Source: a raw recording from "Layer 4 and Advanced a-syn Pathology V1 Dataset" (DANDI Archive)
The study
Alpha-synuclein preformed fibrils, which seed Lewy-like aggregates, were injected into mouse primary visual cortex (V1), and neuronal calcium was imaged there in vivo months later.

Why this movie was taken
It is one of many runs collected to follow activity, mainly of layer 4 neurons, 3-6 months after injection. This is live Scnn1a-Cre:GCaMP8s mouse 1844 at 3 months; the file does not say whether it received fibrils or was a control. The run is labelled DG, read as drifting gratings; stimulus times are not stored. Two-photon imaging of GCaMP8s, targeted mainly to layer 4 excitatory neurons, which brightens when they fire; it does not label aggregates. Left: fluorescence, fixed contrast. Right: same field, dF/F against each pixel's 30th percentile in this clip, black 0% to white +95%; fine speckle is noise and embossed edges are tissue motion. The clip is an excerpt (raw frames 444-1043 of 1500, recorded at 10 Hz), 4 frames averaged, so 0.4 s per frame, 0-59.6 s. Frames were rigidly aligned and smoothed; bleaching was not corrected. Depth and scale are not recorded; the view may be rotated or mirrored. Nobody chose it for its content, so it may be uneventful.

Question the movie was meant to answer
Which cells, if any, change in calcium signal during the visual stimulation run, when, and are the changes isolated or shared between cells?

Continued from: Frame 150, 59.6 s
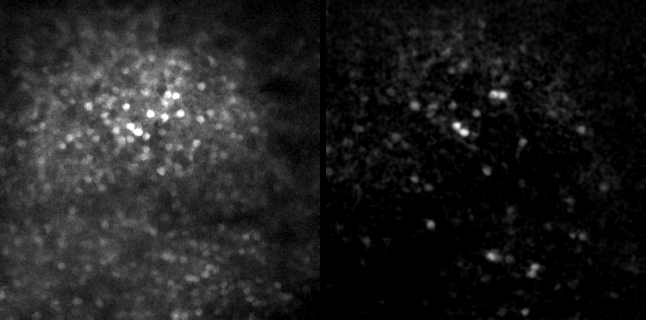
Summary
Layer 4 excitatory neurons relay thalamic visual input into cortex. Firing lets calcium in, GCaMP8s reports the rise, and clearance dims the soma again. Here strong responses stay in small, shifting subsets that take turns, on top of a weaker field-wide signal that rises and falls about every 4 s. Activity is sparse at 0 s and in the first lull at 1.2-1.6 s; about ten scattered neurons overlap near 9.6 s. By 19.6 s an inner-margin dense-patch neuron and a tight sparser-patch couple are among the strongest. After a lull near 29.6 s, a longer-lasting dense-patch set follows, then the sparser patch becomes more active near 36 s. A scattered group comes on at 38.8-39.6 s and decays at different rates. Activity thins by 44.4-45.2 s, and a new core is clear at 47.6 s. The broadest episode spans about 52-55.6 s and runs down to a lull at 56.8-57.6 s. Two adjacent dense-patch pairs then dominate to 59.6 s. Roughly twice as many somata are active at once in the last 20 s as in the first 30 s. Signals lasting seconds probably reflect repeated firing.

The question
The movie answers much of this. Many individual neurons in both patches change, at different times: compare 0, 19.6, 39.6, 47.6 and 59.6 s, where the leading cells largely differ. The changes are both isolated and shared. Strong rises belong to subsets with staggered onsets and unequal durations, among many inactive neighbours. Beneath them, the whole field dims near 1.6, 13.6, 17.2, 21.2, 25.6, 29.6, 45.2 and 57.2 s, with shallower dips close to the same 4.0 s beat between. Somata follow this beat even after their surroundings are subtracted, and the active set changes fastest as each dip recovers. All five grating runs examined, from three mice, carry a 4 s rhythm; a spontaneous run from a fourth mouse does not. The rhythm therefore probably follows the grating sequence, so part of the activity is likely stimulus-driven. Stimulus times are still needed to say which cell answered which grating, and unknown treatment and unlabelled aggregates prevent any conclusion about fibrils.

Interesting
1. Adjacent neurons sometimes activate together (couple at 19.6 s, pairs at 59.6 s) yet can separate, as inner-margin neighbours did at 39.6-42.8 s. Local shared input with individual tuning could explain this. I am moderately sure, because optical spillover can mimic pairing. Neuropil-corrected single-cell traces, compared with distance-matched pairs over repeated gratings, would test it.

2. Neurons with near-shared onsets at 38.8-39.6 s stayed active for different lengths of time. They may differ in adaptation, inhibition or tuning. I am fairly sure of the durations but not the cause. Repeated timed gratings with spike inference, then targeted electrophysiology, could separate these.

3. The field-wide signal beats every 4.0 s, swinging more in absolute terms where labelled tissue is brighter, while the same cells stay sharp in the dips. In layer 2/3 of mouse V1, neuropil answers drifting gratings more reliably than nearby somata and is coherent over at least 200 µm (PMC5519560), so a shared neuropil response fits better than a focus shift. I am fairly sure of the rhythm and moderately sure that gratings cause it; a little screen light reaching the detector is not excluded. Stimulus timestamps, blank-screen trials and a calcium-insensitive reference fluorophore would settle it.

